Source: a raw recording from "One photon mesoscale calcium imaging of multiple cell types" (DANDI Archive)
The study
The collection holds widefield calcium imaging of mouse dorsal cortex with GCaMP6 in one neuron class: excitatory neurons (awake or anaesthetised) or PV, SOM or VIP inhibitory interneurons (awake), so that cortex-wide activity can be compared across brain states and cell types.

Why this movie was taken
It is one of the awake SOM interneuron recordings; no stimulus or behaviour is recorded, and it was not chosen for its content. Both hemispheres are seen from above, nose up. Left: raw fluorescence at 470 nm excitation, vessels dark. Right: 470 nm dF/F minus 395 nm (largely calcium-insensitive reference) dF/F, each against the pixel's median in this clip; brighter means more calcium, black -3.9%, white +11.4%. The signal is pooled; single cells are not resolved. Frames were taken at 10 Hz per wavelength and 3 are averaged per movie frame (0.3 s), giving 200 frames from 0 to 59.7 s, an excerpt of a longer run. The right panel is smoothed, with dim and saturated pixels damped. There is no motion or bleaching correction; vessel-shaped changes and flicker outside the brain are residual blood or movement signals. Scale is not reliably recorded; the picture may be mirrored.

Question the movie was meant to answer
How does pooled SOM interneuron calcium vary over time and across the dorsal cortex of an awake mouse, and how do the two hemispheres compare?

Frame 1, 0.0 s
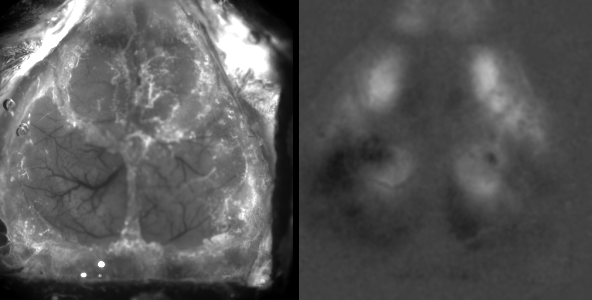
Somatostatin (SOM) interneurons across the dorsal cortex are already active in a regional pattern, with pooled calcium raised in roughly matching territories of both hemispheres. SOM cells are GABAergic. In other work, many are Martinotti cells whose axons climb to layer 1 and inhibit the distal dendrites of pyramidal neurons. Local pyramidal cells drive them through facilitating synapses, VIP interneurons inhibit them [PMC4960236], and neuromodulators linked to arousal and movement tune them. GCaMP6 reports their calcium, so this signal probably mixes somata with superficial axons and dendrites, and it lags spiking. The recording asks whether this inhibition rises across the whole cortex, by region, or on one side.

The strongest activity lies in paired anterolateral frontal territories, probably motor cortex, and extends further back and laterally in one hemisphere. A weaker pair sits behind, beside the midline, perhaps limb or trunk somatosensory cortex. Medial frontal cortex stays near its median, while part of the lateral cortex in one hemisphere and a posteromedial patch in the other fall below it. Movement could recruit such a motor-sensory pattern, but behaviour was not recorded. In both dips the 470 nm fluorescence itself sits at or just above its median and the subtracted reference is about 1.5-2% high, so they need not mean reduced SOM activity and may exaggerate the hemispheric difference. One frame cannot show whether activity is rising or falling.

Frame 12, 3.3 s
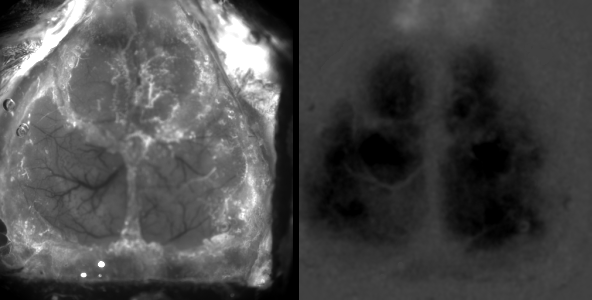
SOM interneurons pass from a brief regional burst into a low-calcium state shared by both hemispheres. The frontal signal collapses within 0.6 s while the paired territories beside the midline, probably limb or trunk somatosensory cortex, strengthen and spread, more strongly in one hemisphere. The peak thus shifts backward, perhaps because motor and sensory circuits are recruited in succession. By 1.2 s most of this has ended. A first trough in the parietal cores and medial frontal cortex is deepest at 1.5 s and partly recovers by 2.1 s. Small lateral patches stay active until about 2.1 s, at unmatched positions in the two hemispheres, before calcium falls again across almost the whole dorsal cortex by 3.3 s.

Such a shared fall suggests loss of a common drive, such as local pyramidal input or arousal-linked modulation, though VIP inhibition could contribute. Delayed blood inflow should darken the 395 nm reference over the recently active cores, but the reference implied by the raw and corrected signals stays about 1-2% above its median there. That offset makes the troughs look deeper, yet the 470 nm signal itself still falls by several per cent. A vein beside the core stands out because it falls less than the tissue, as expected if it carries little indicator. Below-median calcium means less activity than usual here, not silence.

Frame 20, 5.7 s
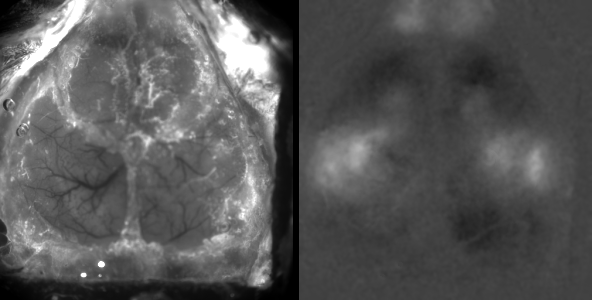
SOM interneurons leave the shared low-calcium state region by region, and the hemispheres come out of step before they match. One hemisphere leads: a lateral parietal patch rises by 3.6 s and strengthens through 4.5 s, while its counterpart is mostly still below median. By 4.8 s a more anterolateral patch is active in the lagging hemisphere, with a faint match opposite. By 5.4 s broad lateral territories, probably whisker or face somatosensory cortex, are active in both, and they remain so at 5.7 s. Sensory input from whisking or facial movement could recruit local pyramidal cells and, through them, SOM cells; callosal input may help align the two sides, as it does between barrel cortices in quiet mice [PMC8253780].

Frontal and posteromedial cortex recover only partly, so this is not a cortex-wide rise. The paired cores beside the midline stay low through 5.1 s, even as adjacent tissue activates, then return to median or above within about 0.6 s on both sides. So abrupt a recovery, with little change in the reference, fits returning SOM drive better than slow blood clearance.

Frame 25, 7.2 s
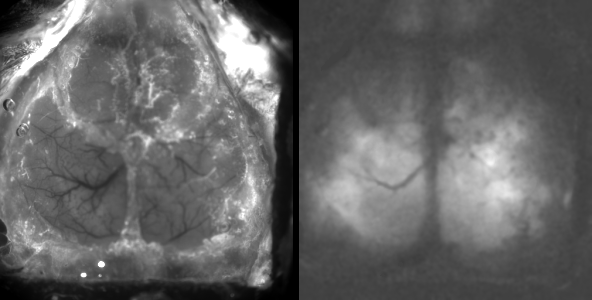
SOM interneurons now pass from a sharply regional pattern to shared activity across most of posterior cortex, with recruitment running broadly front to back. At 6.0-6.3 s calcium falls below median in anterolateral frontal and posteromedial cortex, probably visual and retrosplenial areas, while a matching oblique band forms in each hemisphere from lateral somatosensory toward medial frontal cortex. The bands widen through 6.6 s and fill parietal cortex by 6.9 s. Posterior cortex then swings from trough to strong activity within about 0.6 s, while one anteromedial patch dims.

A spreading wave of pyramidal excitation could recruit SOM cells this way, as could arousal or movement; the sequence alone cannot separate them. The steep, bilateral rise fits calcium better than slow blood inflow. The vein and midline sinus look dark because they brighten only part as much as the tissue, which fits light scattered into vessels holding little indicator. The hemisphere with the deeper posterior trough ends brighter, so timing is shared more closely than amplitude.

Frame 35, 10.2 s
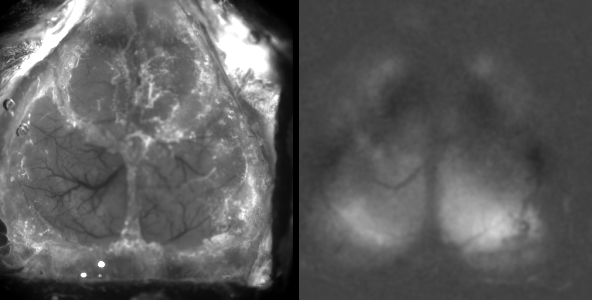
SOM interneurons repeat the posterior activation as a second, stronger cycle, so the burst at 7.2 s was one of a series. Posterior activity has largely collapsed by 7.8 s, leaving matching parietal foci, probably limb or trunk somatosensory cortex, and a lateral band in one hemisphere. The foci strengthen at 8.1 s, and activity fills posterior cortex by 8.7 s. It peaks in the 9.3 s frame, then drops sharply by 9.6 s. At 10.2 s it persists mainly in far posterior, probably visual cortex, repeating the front-to-back order.

Meanwhile matching frontal bands sink below median, deepest around 8.1-8.7 s, then anterolateral frontal cortex recovers slightly as parietal activity fades. SOM inhibition thus shifts between regions, perhaps following travelling pyramidal drive, with VIP inhibition or blood possibly deepening the dips.

Timing remains largely bilateral, but one posteromedial territory, probably visual or retrosplenial, exceeds the display ceiling while its counterpart does not. That is the hemisphere that ended brighter before; stronger drive or uneven indicator expression could explain it.

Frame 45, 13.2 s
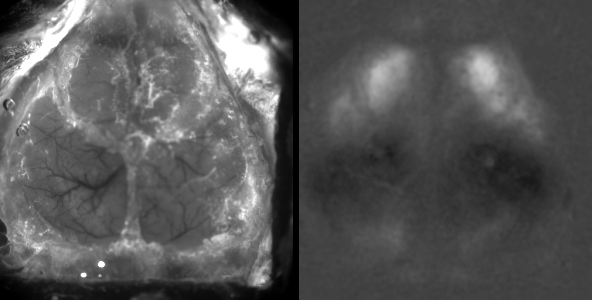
SOM interneurons complete a third posterior burst, then shift their activity to frontal cortex. By 10.8 s activity spreads forward from visual cortex into parietal and medial frontal cortex while anterolateral frontal cortex sinks. It weakens at 11.1 s, resurges across posterior cortex by 11.7 s, and is near median almost everywhere by 12.6 s, apart from small parietal foci. At 12.9 s frontal and far posterior, probably visual, cortex rise together on both sides. By 13.2 s visual cortex has faded, matching anterolateral frontal territories, probably motor cortex, are strongly active and parietal-somatosensory cortex is below median.

This resembles the opening pattern, so frontal and posterior inhibition tend to take turns, perhaps with switches between movement-related and other cortical drive, but the brief joint rise shows that they are not strictly opposed. The forward spread shows that recruitment is not always front to back. The new trough forms within 0.6 s and largely spares visual cortex, although that was also strongly active, so delayed blood inflow alone explains it poorly.

The posteromedial asymmetry is nearly proportional, about twofold at both 10.2 and 11.7 s, which fits a fixed regional difference in expression or responsiveness.

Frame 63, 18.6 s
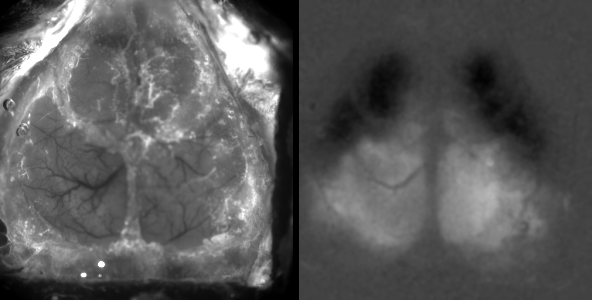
SOM interneurons hold frontal activity for several seconds, then hand it backward until the cortical pattern inverts. Paired anterolateral frontal territories, probably motor cortex, remain active through 16.8 s, dipping around 15.3-15.6 s, while parietal cores are lowest around 15.0-15.9 s and posterior cortex keeps sinking until about 16.5 s. By 16.8 s activity fills lateral somatosensory territories in both hemispheres. At 17.7 s frontal activity is fading and small parietal-lateral patches remain, and by 18.6 s posterior cortex is strongly active with frontal cortex well below median. A sustained motor-related state, perhaps movement, could drive the first phase; travelling pyramidal drive could explain the handover.

The hemisphere with the deeper posterior trough again ends brighter, by about twofold in posteromedial cortex, suggesting greater signal gain there, from expression or stronger modulation.

The vein and midline sinus look brighter than tissue during the trough and darker during the burst, as expected if they carry little indicator. The implied 395 nm reference over the focal parietal dips stays within about 1% of its median and does not darken as blood inflow would predict, so locally reduced SOM activity explains them better.

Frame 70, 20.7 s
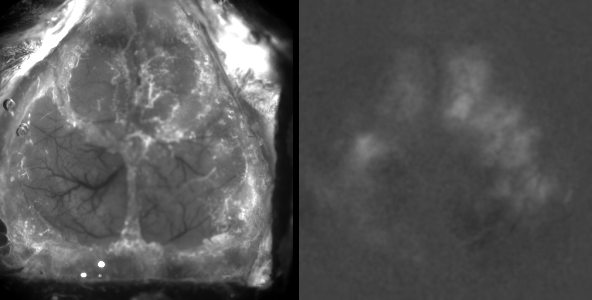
SOM interneurons let the posterior burst fade and then pass activity forward in a few steps, with one hemisphere leading. The deep frontal trough mostly recovers by 18.9 s while posterior cortex stays active and pulses again at 19.2 s, so frontal and posterior inhibition do not simply mirror each other. By 19.8 s posterior calcium is near median and paired medial frontal troughs have formed. Posterior cortex rebounds at 20.1 s, strongly in posterolateral cortex but only about half as far medially; a medial frontal focus then strengthens in the leading hemisphere. By 20.7 s that hemisphere has an active band from frontal to lateral somatosensory cortex, whereas the other shows weak frontal activity and one parietal-lateral focus. Posterior cortex is now near or slightly below median.

Pyramidal drive spreading forward could recruit these cells, with lateralised movement or sensory input perhaps adding the asymmetry. The hemisphere with weaker frontal activity had the brighter parietal focus at 18.9 s and has it again now, and its posterolateral rebound is the stronger one. One hemisphere-wide gain therefore cannot explain the difference; regional gain, regional drive or both probably contribute.

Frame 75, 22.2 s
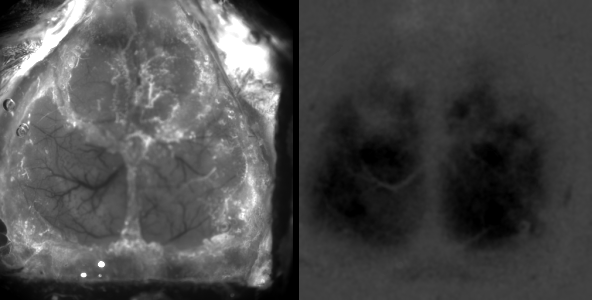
SOM interneurons lose their brief frontal-lateral activity and fall into a low-calcium state across most of the dorsal cortex, with the decline running back to front. At 21.0 s frontal activity is more nearly bilateral, but posterior cortex in the leading hemisphere is already sinking. By 21.3 s both posterior territories are low and the active bands have largely collapsed. Frontal patches last longest in the other hemisphere, until about 21.9 s; by 22.2 s the trough reaches medial and lateral frontal cortex on both sides.

Shared drive, from pyramidal cells or arousal-linked modulators, probably drops, as at 3.3 s, with VIP inhibition perhaps contributing. The posterior fall within about 0.6 s, in tissue recently near median, argues against blood inflow alone. The implied reference rises by up to about 1%, whereas inflow should darken it, so subtraction deepens the trough slightly without evidence of added blood. The leading hemisphere loses activity earlier and sinks deeper posteriorly, so each side's frontal circuits can briefly sustain SOM activity independently. The midline sinus and vein also dim, but by only 1-2%, less than the tissue, consistent with scattered light and little indicator there.

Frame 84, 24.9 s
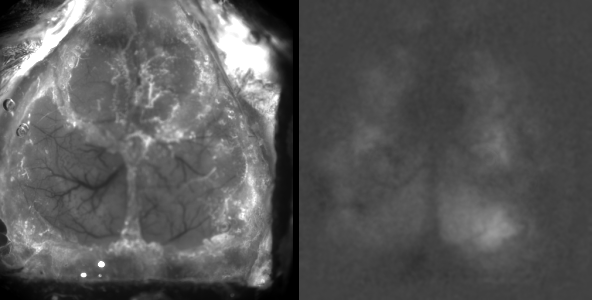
SOM interneurons leave the shared trough from front to back, then ignite posterior cortex mainly in one hemisphere. At 22.8 s a lateral patch, probably whisker or other somatosensory cortex, is active only in the hemisphere with the deeper posterior trough; a weaker, more anterior match appears opposite by 23.1 s, and the first patch fades by 23.4 s. Frontal to anterolateral somatosensory territories become active on both sides by 24.0 s, more strongly in the opposite hemisphere, while posterior cortex stays low. Posterior cortex then climbs to near median by 24.6 s with one focus, probably in visual cortex, which spreads toward the midline by 24.9 s; its counterpart rises only weakly.

The lateral patch could reflect lateralised sensory or movement input. The focal start suggests local pyramidal excitation recruiting nearby SOM cells, with weak interhemispheric coupling this time: far posterior calcium is about five times higher on one side. Opposite frontal and posterior asymmetries again argue against one hemisphere-wide gain. The parietal cores, still deep at 24.3 s, largely recover within 0.3-0.6 s alongside posterior cortex, which fits returning SOM activity better than slow blood clearance alone.

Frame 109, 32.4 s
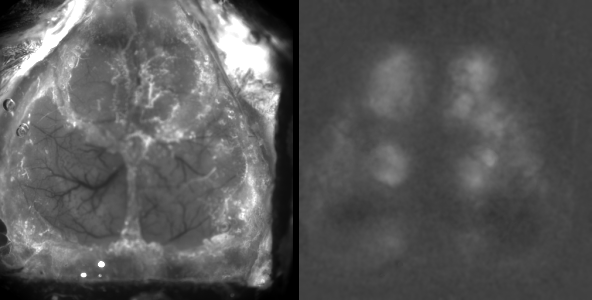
SOM interneurons turn the one-sided posterior ignition into repeated bilateral posterior pulses, then move activity forward into paired frontal and parietal territories. Lateral and parietal cortex of both hemispheres join by 25.5 s, and matching posterolateral foci, probably in visual cortex, follow by 26.1 s, so the weak hemispheric coupling I inferred was at least partly a lag. Posterior activity peaks at 27.3 and 27.9 s over deep frontal troughs and fades by 28.8 s, leaving parietal and medial frontal troughs. Visual cortex then reactivates on both sides at 29.1 s and stays weakly raised to 30.0 s.

From 29.1 s small parietal foci emerge beside the lateral somatosensory troughs. One core strengthens well ahead of its partner at 30.6 s, and by 31.2 s frontal, parietal and lateral cortex are broadly active while posterolateral cortex dips. Frontal activity peaks at 31.8 s, then activity contracts to frontal and parietal cores, probably motor and limb or trunk somatosensory cortex. Movement could recruit both through local pyramidal drive and sustain them longest.

The parietal cores deepen after only weak activity there, then become active, which favours changing SOM drive over blood alone. The leading core lies in the hemisphere with the weaker posterior burst, again indicating regional rather than hemisphere-wide asymmetry.

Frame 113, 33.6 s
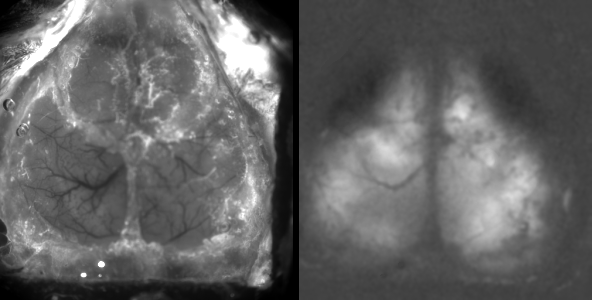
SOM interneurons drop their paired frontal activity within one 0.3 s frame, then join a nearly synchronous burst across posterior, parietal and medial frontal cortex. The parietal cores, probably limb or trunk somatosensory cortex, weaken at 32.7 s but stay active through the switch, while posterolateral cortex dips. By 33.0 s a medial frontal focus appears in one hemisphere and matching anterolateral frontal troughs form. Broad bilateral activity follows by 33.3 s and strengthens by 33.6 s.

The frontal troughs precede the burst, so broad posterior activation is unlikely to trigger them; withdrawn motor-related drive or VIP inhibition could. Shared thalamic, callosal or arousal-linked input might recruit pyramidal cells and then SOM cells this abruptly, hiding any travelling order between frames.

The hemisphere with the deeper posterior trough again ends brighter posteriorly, but the other has the brighter parietal core, supporting regional differences. Those cores remain above median after seconds of activity, which argues against an obligatory delayed blood dip.

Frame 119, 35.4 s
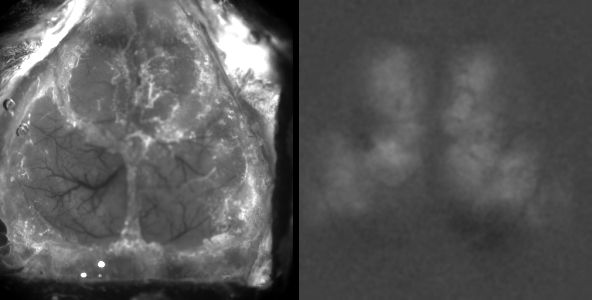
SOM interneurons end the broad burst in two steps, then shift activity back into frontal cortex. The burst holds through 34.2 s, falls almost everywhere by 34.5 s, then rebounds at 34.8-35.1 s in parietal, lateral and medial frontal territories while far posterior, probably visual, cortex stays near median. By 35.4 s parietal activity has weakened, frontal activity has spread anteriorly and laterally on both sides, and posterior cortex dips, most clearly in the hemisphere that burst harder there.

The selective rebound suggests that parietal and posterior circuits briefly shared a drive, then separated, with pyramidal input probably returning only to parietal and neighbouring areas. The anterolateral frontal troughs shallow when the burst drops, return weakly with the rebound, then give way to activity. They therefore vary with the burst even though they began before it, as a common switch in drive or long-range competition between networks could produce.

The parietal cores, active in sampled frames since 31.2 s, still show no delayed dip, further weakening an obligatory blood explanation.

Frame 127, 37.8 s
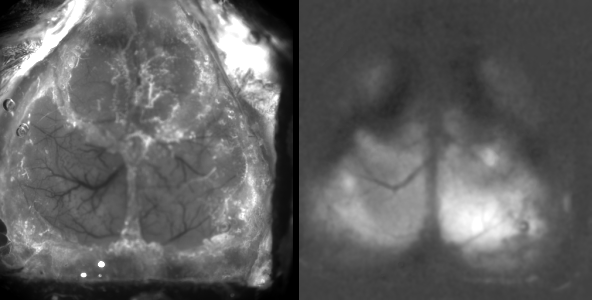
SOM interneurons drop their frontal-lateral activity, then start a posterior burst that advances forward. Frontal and lateral somatosensory territories peak bilaterally at 35.7-36.0 s and have largely collapsed by 36.3 s. By 36.9 s matching troughs run from medial frontal to lateral somatosensory cortex, while posterior, probably visual, cortex ignites broadly in one hemisphere and as a posterolateral focus in the other. Activity reaches parietal cortex on both sides by 37.5 s and strengthens at 37.8 s, as the troughs shrink toward frontal cortex. Pyramidal drive spreading forward could recruit SOM cells in this order.

Small anterolateral frontal patches stay above median beside the troughs, so frontal inhibition is not switched off as a unit. One small parietal focus holds near its median inside a trough and then brightens ahead of and with the burst, suggesting locally maintained drive.

The troughs follow activity in much of the same tissue, but the implied reference does not darken as they deepen, and parietal tissue recovers rapidly, so changing SOM activity explains them better than delayed blood inflow. The hemisphere with the deeper posterior dip again ends brighter.

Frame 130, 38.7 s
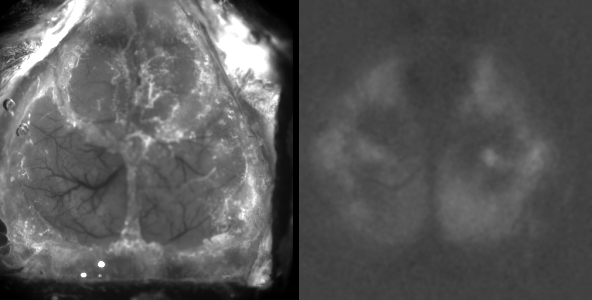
SOM interneurons end the posterior burst abruptly and reactivate frontal and lateral somatosensory cortex on both sides. The burst holds at 38.1 s and strengthens slightly in posterior and parietal cortex of both hemispheres, then falls everywhere by 38.4 s, by a third or more in most posterior and parietal territories, and is only weakly above median by 38.7 s. A fall this quick probably approaches GCaMP6's own decay, so spiking likely dropped sharply, as if pyramidal drive were withdrawn from both hemispheres together.

The frontal troughs shallow as the burst falls, but the small anterolateral frontal patches also fade at 38.4 s. Broader frontal and lateral activity appears only at 38.7 s, after the posterior decline has begun. Release from competition between networks, or a new movement-related drive, could explain that order.

The compact parietal focus weakens but outlasts the burst around it, with a fainter, elongated partner opposite. Surrounding parietal tissue returns to median or just below, which supports locally sustained drive at the focus.

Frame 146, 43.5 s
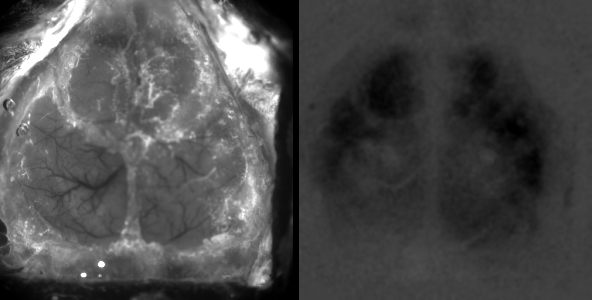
SOM interneurons cycle through a shared trough, a one-sided parietal activation, a brief bilateral frontal phase and a strong posterior burst, then fall again. By 39.6 s calcium is below median across most cortex, so the compact parietal focus no longer holds its activity. At 39.9-40.2 s its partner in the other hemisphere activates almost alone, perhaps through lateralised limb or trunk input. Anterolateral frontal bands follow on both sides at 41.1 s, over parietal and posterolateral troughs.

By 42.0 s those troughs have become a bilateral burst, strongest in the parietal cores and reaching medial frontal cortex by 42.6 s. Shared pyramidal drive could recruit both sides, while the previously active core stays brighter, suggesting a local bias that has switched hemisphere since 38.7 s.

At 43.5 s frontal and lateral cortex sink deepest, while the brightest parietal cores stay near median. Blood inflow following the burst would predict the reverse, and the implied reference in frontal cortex is slightly above its median rather than darkened, so withdrawn drive fits better.

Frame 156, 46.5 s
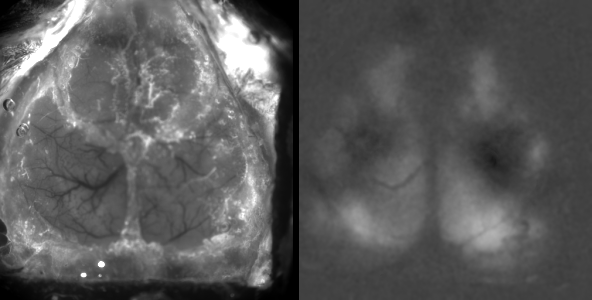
SOM interneurons recover from the shared trough region by region, then enter a posterior burst that frontal cortex joins within 0.3 s and that leaves mainly one hemisphere's parietal core behind. Frontal calcium is already returning toward median by 44.1 s as the trough moves into parietal and lateral cortex. By 45.0 s it has contracted to paired parietal cores, probably limb or trunk somatosensory cortex, before frontal cortex briefly sinks again at 45.3 s. Medial parietal and posterior tissue recovers by 45.9 s. At 46.2 s posterior cortex activates with one core partly included, and by 46.5 s frontal and small lateral territories are active too, around a core that is still clearly low in the hemisphere with the stronger posterior burst and nearly recovered in the other.

Shared pyramidal drive could recruit these separate regions while bypassing the low core, so frontal and posterior inhibition need not oppose each other. The hemisphere with the deeper posterior trough again ends brighter.

The cores, brightest in the preceding burst, sink latest and recover last, an order that delayed inflow could mimic. However, the implied reference there moves by only about 1% or less while the calcium signal falls by about 9% or more, so withdrawn local drive or VIP inhibition fits better.

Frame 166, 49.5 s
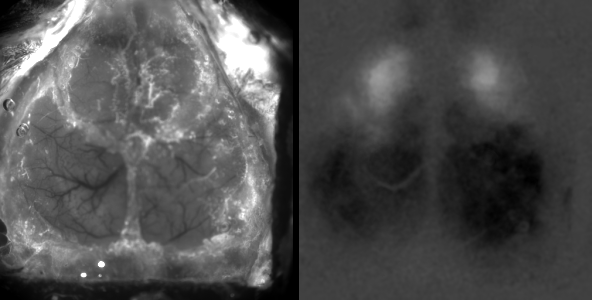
SOM interneurons move their activity from posterior to frontal cortex, then to the parietal cores and back to frontal cortex, ending in a deep parietal-posterior trough. Anterolateral frontal activity, probably motor, peaks bilaterally at 46.8 s, and by 47.1 s the posterior burst has mostly faded while the low cores join bands running from medial frontal to lateral cortex. Frontal activity then inverts into paired troughs by 48.0 s as one parietal core activates; its partner follows, and both peak at 48.3 s, the partner more weakly. Pyramidal drive may thus pass from motor to limb or trunk circuits, one hemisphere leading.

Frontal cortex swings from below to above median between 48.6 and 48.9 s while the cores remain active, so the two can overlap briefly. By 49.5 s frontal activity is stronger but the cores and posterior cortex have sunk together, deepest in the hemisphere with the stronger burst. Posterior tissue had stayed near median for over a second after its burst, and the implied reference darkens by only about 1% or less, so this abrupt fall suggests withdrawn drive or VIP inhibition more than delayed blood inflow alone.

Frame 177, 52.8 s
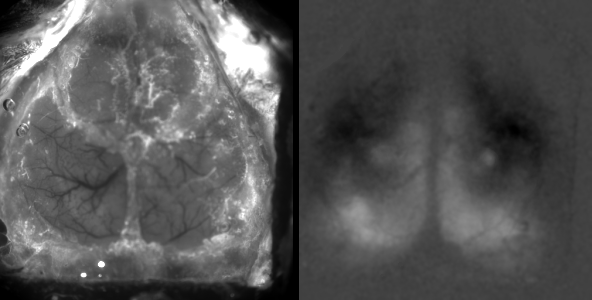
SOM interneurons sustain frontal activity through a brief posterior activation, then drop it as a stronger posterior burst begins. Paired anterolateral frontal territories, probably motor cortex, strengthen at 50.1 s and remain active while far posterior, probably visual, cortex rises bilaterally at 50.7-51.0 s. Frontal and posterior inhibition can therefore overlap, as though separate pyramidal drives recruit them. One parietal core rises with the posterior activation, whereas its partner only climbs to about median. Frontal calcium peaks at 51.6 s with that core still slightly raised, although posterior cortex has already sunk again; movement could sustain this motor-limb pattern.

By 52.2 s frontal activity has weakened and lateral-parietal troughs deepen; by 52.8 s frontal cortex is below median and activity fills posterior and medial parietal cortex on both sides. Withdrawn motor-related drive could permit this switch, or a common input could produce it.

One lateral trough persists while a small parietal focus at its edge reactivates, suggesting local drive within a low-activity region. Posterior asymmetry now depends on site: the usual side still leads modestly near the midline, far posterior cortex is even, and the other side leads posterolaterally. A deeper preceding trough therefore does not reliably predict a brighter burst.

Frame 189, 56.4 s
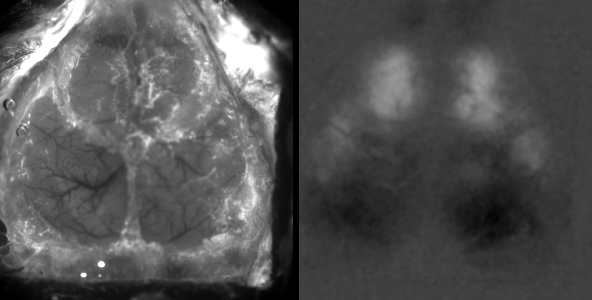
SOM interneurons wind down the posterior burst and then rebuild frontal and lateral activity, while low calcium moves from front to back. The burst has largely faded by 53.4 s, and matching troughs run from medial frontal to lateral cortex. Medial and parietal activity rebounds weakly at 54.0 s, and the frontal troughs are deepest at 54.3 s. By 54.9 s frontal territories, probably motor cortex, are crossing their median while the low calcium lies in parietal cortex, and by 55.2 s they are clearly active. Lateral territories, probably whisker or face somatosensory cortex, follow on both sides by 55.8 s. Both remain raised at 56.4 s as the posterior trough deepens for a second time, more in one hemisphere.

Movement and whisking could drive this motor-sensory pattern through local pyramidal cells. The rapid frontal reversal fits calcium, and the implied frontal reference brightens rather than darkens while the trough forms, so that trough is not explained by newly arriving blood. Posterior calcium holds at or above median for nearly 2 s after the burst, drops within about 1 s, partly recovers and falls again, so withdrawn drive probably contributes more than one slow blood response.

The small parietal focus fades with its surroundings, so its local drive was only transient.

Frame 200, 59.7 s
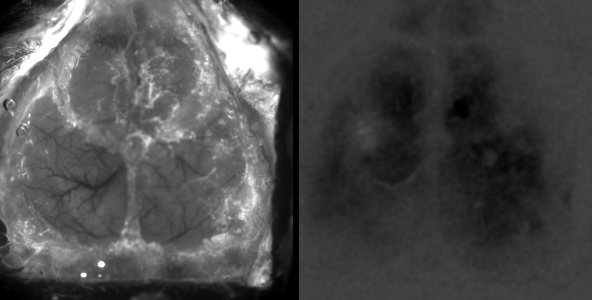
SOM interneurons end the clip by losing frontal and lateral activity and entering another shared trough, after a brief interruption and rebound. Frontal activity nearly collapses by 57.0 s as weak parietal foci appear on both sides. At 57.3-57.6 s frontal activity is rebuilding, and posterior cortex has swung from trough to activity mainly in one hemisphere. Frontal and lateral territories peak at 57.9 s together with that one-sided posterior activity, weaken at 58.2 s, and by 58.5 s frontal cortex is near median. Renewed motor-sensory drive followed by its withdrawal could explain this.

By 59.1 s the trough spans frontal, lateral and parietal cortex but spares far posterior, probably visual, cortex; by 59.7 s it extends further back in the hemisphere of the posterior rebound. A lateral parietal focus outlasts its surroundings, suggesting local drive, before weakening. The frontal cores reach their minimum at 59.1 s, about 1.2 s after their peak. The implied frontal reference meanwhile returns upward to its median, so newly arriving blood does not explain the trough and withdrawn drive fits better.

Across the clip, the hemispheres share timing more reliably than amplitude or local foci: paired regions correlate at 0.90-0.98 with no lag resolvable at 0.3 s.

